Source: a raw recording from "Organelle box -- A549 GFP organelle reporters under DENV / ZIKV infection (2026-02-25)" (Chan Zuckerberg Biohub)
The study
Live A549 human lung adenocarcinoma cells, each well carrying one GFP-tagged organelle marker, were imaged in 3D on a spinning-disk confocal in two uninfected wells, one Dengue-virus well and one Zika-virus well. The collection allows organelle and cell appearance to be compared across conditions and time.

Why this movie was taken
It is one field of uninfected control well A1, one of 18 control fields with this marker; it was not selected for any event. Left: GFP-tagged EDC4, a P-body marker, as the archive's maximum projection, which may not span the cells' whole depth. Right: label-free phase, one plane, reconstructed from brightfield. Scale 0.352 µm per pixel. There are only 4 frames, at 0, 6, 12 and 18 h after the first; filming began a few hours after virus was added to the infected wells. Cells can move, divide or detach unseen between frames. Fluorescence is reduced in size, shown at gamma 0.7 with fixed contrast, and the brightest parts can saturate. Bleaching, drift and focus are uncorrected. Machine-predicted nucleus and membrane channels are not shown.

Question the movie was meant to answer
Without added virus, how do the EDC4-GFP signal and the cells' number, shape and arrangement compare across the four time points, and what, if anything, changes?

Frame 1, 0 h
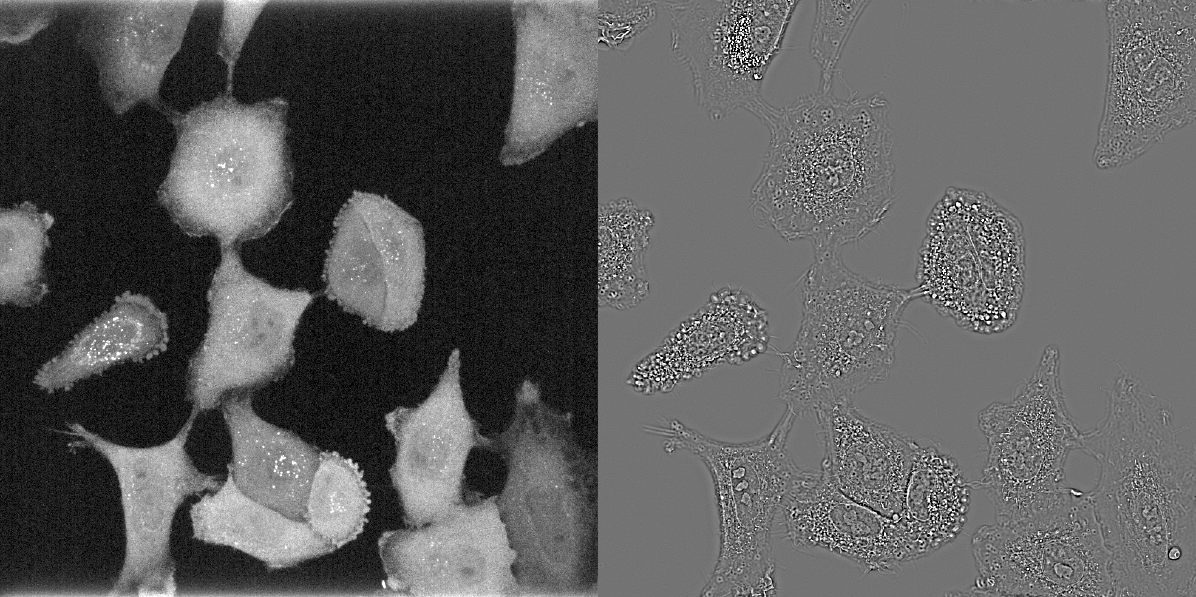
These A549 lung carcinoma cells carry GFP-tagged EDC4, a scaffold that binds both the decapping enzyme DCP2 and its partner DCP1, which otherwise hold each other only weakly [PMC11530239]. EDC4 concentrates in P-bodies, condensates of untranslated mRNA and decay proteins that dissolve as cells enter division, re-form late in cytokinesis and grow more numerous through S phase [PMC3534667]. Dengue infection of A549 cells moves some P-body proteins, such as XRN1, to viral replication sites [PMC5309953], so this virus-free well shows how much the marker and the cells vary on their own over 18 h.

At the start the culture is sparse, with roughly 17 whole or partial cells covering a little over a third of the field, several joined by thin processes or tight contacts. EDC4 already sits in both pools: a diffuse signal fills each cell, and small puncta, presumably P-bodies, gather mainly around the nucleus. P-body load differs sharply between neighbours. The small tapered cell holds about 50 puncta, while the angular cell beside it has only a dozen or so faint ones despite a stronger diffuse pool. Differences in expression, cell cycle or stress could each explain this. The rounded body tethered to the angular cell is probably two cells pressed together, since a sharp border divides a weaker from a stronger diffuse pool and each side has its own puncta. This pair, the tapered cell and a few others have knobbly, bleb-like margins and coarse granules in phase, probably reflecting retraction or incomplete spreading; one frame cannot tell which. None shows the fragmentation expected of a dying cell.

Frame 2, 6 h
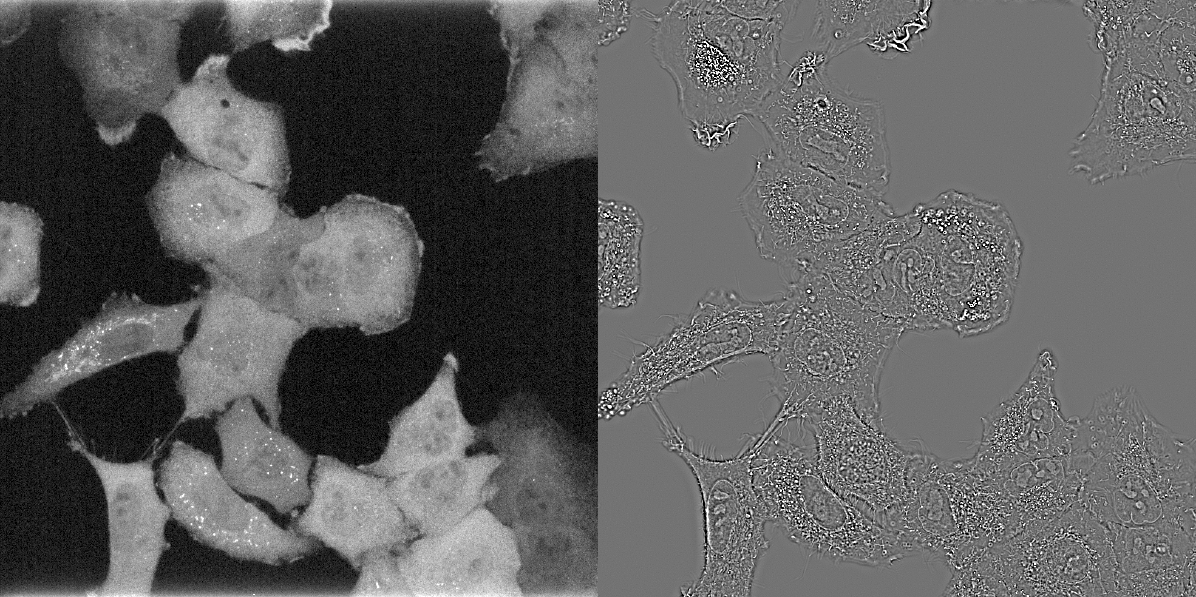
Over these six hours the uninfected cells have spread, crept together and become more numerous, so the culture looks healthy and active. I count a little over 20 whole or partial cells, up from roughly 17, covering nearly half the field. Two cells now abut along a straight border where the single large cell sat, so it may have divided, but unseen migration could give the same picture. The tightly pressed pair has opened out: a cell with the weaker diffuse EDC4 pool now spreads between the rounded, brighter part and the angular cell, probably the dimmer partner unfolding. Phase resolves three nuclei across this group. Most knobbly margins have smoothed, though the cell at the left edge keeps its own, and the tapered cell has lengthened to meet its angular neighbour. That makes those margins a reversible state, probably incomplete spreading or a passing contraction, rather than early death. Ruffled edges on the upper cells suggest active membrane movement.

EDC4 still occupies both pools, but puncta have become sparser across the field, from about 14 to 8 per 1000 µm² of cell, with fewer in total despite the added cells. The diffuse pool is only slightly weaker, so some P-bodies may have dissolved, although flatter cells also change what the projection captures. The trend is not uniform. The elongated cell in the lower cluster carries roughly 25 puncta; if it is the nearly puncta-free cell from that spot, its P-bodies assembled within six hours, though the cells may have swapped places. The tapered cell stays puncta-rich and the angular one puncta-poor, so part of the heterogeneity persists.

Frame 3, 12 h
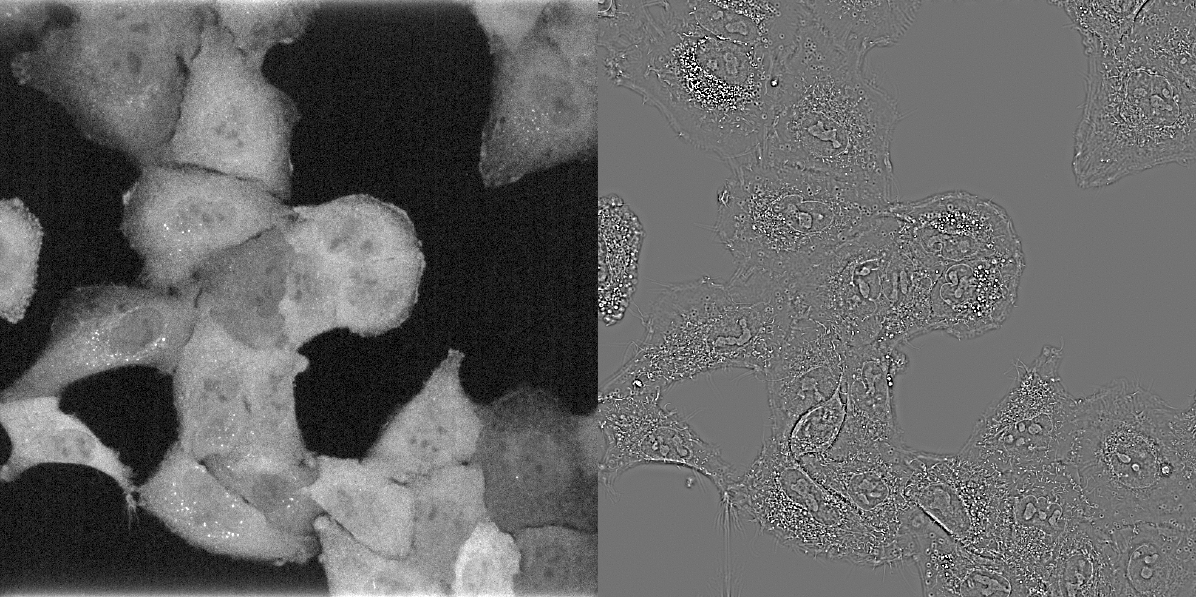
The uninfected cells are knitting into a more continuous sheet, now covering over half the field, and most are spreading rather than rounding up. Gaps in the lower cluster have closed into tight seams, and the ruffled upper edges have flattened. The cell that was tethered by thin processes now forms an arc below the tapered cell. Fine fibres extend down from its remaining contact, probably retraction fibres left as it moved. The rounded end of the former pair, where one nucleus was resolved at 6 h, now holds two nuclei with a faint seam and coarse granules beside each. A division between frames would explain this well, though a neighbour could have slid in. Where the angular cell stood with one nucleus there are now three: two either side of a short slit and a third in a lens-shaped body with bright phase edges and its own puncta. Division alone would not readily give three, so at least one cell has probably moved over or under its neighbours. I count roughly 27 cells, and none is clearly dying.

The tapered cell has broadened, and its dense P-body load has thinned to fewer, weaker puncta near the nucleus. Total punctate signal has fallen by more than half, so fusion into fewer bodies does not explain it; dissolution or cell flattening could. The puncta also fall sharply in the dimmer lower-cluster cell, while its elongated neighbour stays rich with an almost unchanged number, so P-body load still varies cell by cell without virus.

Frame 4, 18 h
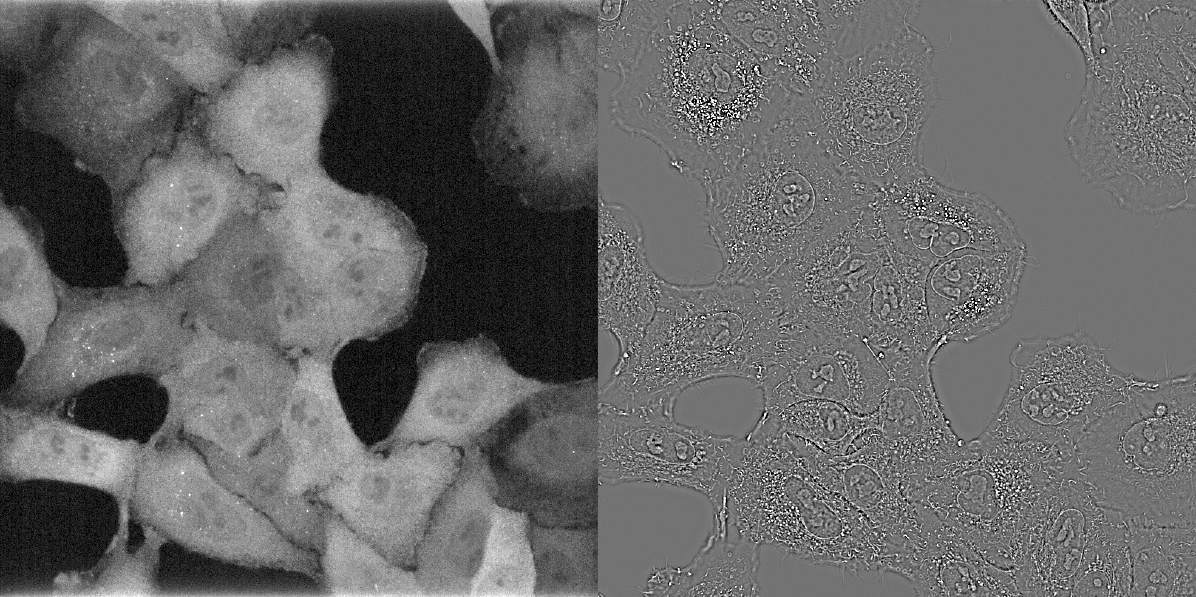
By 18 h the uninfected cells have moved closer to a continuous sheet, covering nearly two thirds of the field, by spreading and migrating more than by adding cells: the count stays at roughly 27. The cell at the left edge has lost its knobbly margin and flattened against the tapered cell, again showing that state is reversible. The arc-shaped cell has broadened to meet the lower cluster, leaving small open spaces with smooth, concave borders, which suggests tension along the cell edges. Another cell has come into view below, sending a process up to that contact. The two nuclei in the rounded end are now separated by a clear curved border, so they belong to two neighbouring cells rather than one binucleate cell. I see no rounded mitotic cell or obvious death.

Three nuclei remain where the angular cell stood. One lies in a separate, narrow cell with a brighter diffuse EDC4 pool; the other two share the dimmer patch beside it, with a phase boundary between them. The brightness difference slightly weakens the idea that the narrow cell is a sister of its neighbour, though thickness affects brightness.

P-bodies are sparser again across the field, now about 3 per 1000 µm² against 6 at 12 h, and clearly fewer in the tapered and elongated cells, yet the tapered cell remains among the richest. The diffuse pool has fallen only about a tenth and the remaining puncta have not blurred, so bleaching or defocus alone is unlikely to explain the loss. Dissolution is plausible, but flattening and the limited projection depth could still contribute. Without virus, P-body load can therefore drift while cell-to-cell differences persist.

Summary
EDC4 scaffolds mRNA decapping and concentrates in P-bodies. Here it occupied a diffuse and a punctate pool throughout, while uninfected A549 cells built a partial sheet, from a little over a third to nearly two thirds of the field. At 0 h about 17 whole or partial cells stood apart or in small clusters, some with knobbly margins. P-bodies, presumed from the puncta, were plentiful in the tapered cell and sparse in its angular neighbour. By 6 h a little over 20 cells had mostly smoothed and made new contacts; puncta were already sparser overall, although an elongated cell in the lower cluster was rich in them. By 12 h roughly 27 cells had tightened their seams, and new nuclei had appeared in the rounded group and where the angular cell stood. By 18 h a similar number of cells enclosed small gaps, and puncta had dropped to about a quarter of their starting density, though the tapered cell stayed among the richest. Division and migration probably both added cells, but neither was seen directly. Cell identities across six-hour gaps are inferred from position and shape.

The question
The movie answers this largely. Cell number, shape and arrangement change clearly: cells increase up to 12 h, knobbly margins mostly smooth between 0 and 6 h, and spreading and contacts extend through 18 h. No clear death is seen. EDC4 keeps its diffuse and punctate pools in all four frames, and cells differ at every time. The clearest EDC4 change is a field-wide fall in detected puncta, from about 14 to 8, 6 and 3 per 1000 µm² of cell; the total count also falls, so it is not just dilution by new cell area. The diffuse signal drops only about 14% and the puncta do not blur, so bleaching or defocus alone is unlikely to account for it; flattening and projection depth could still contribute, so true P-body loss is likely but not proven. Three other control fields, one from this well and two from the second uninfected well, show the same direction, so the decline needs no virus, and an infected field must be compared with controls at the same time point.

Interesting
1. Puncta thin out as the culture spreads (0 to 18 h), in the tapered cell from about 50 to 15 as its visible area roughly doubles. P-bodies may dissolve as attachment or contact raises translation. Confidence is good for fewer detected puncta, low for the cause: the elongated cell gained puncta by 6 h, so spreading alone does not predict load. Test with full-depth stacks, untagged P-body markers and translation labelling at controlled densities.

2. The creased, rounded body at 0 h is probably two pressed cells with different diffuse EDC4 levels. At 6 h a dimmer cell has spread out beside it and one nucleus is resolved at its rounded end; at 12 h two nuclei lie there, and by 18 h a clear border separates them. They may be sisters from a division between 6 and 12 h, or one may have moved in. In other work P-bodies dissolve on entry to division and daughters do not inherit the mother's number [PMC3534667], so unseen divisions could also reset puncta. Confidence is high for two cells at 18 h, moderate for division. Test with membrane and DNA labels, imaged every ten minutes.

3. A cell at the upper left keeps coarse phase granules, gathered beside the nucleus at 0 and 6 h and surrounding it by 18 h. They may be lipid droplets, lysosomes or lamellar bodies. Confidence is moderate for persistence, low for identity. Test with lipid and lysosome dyes.

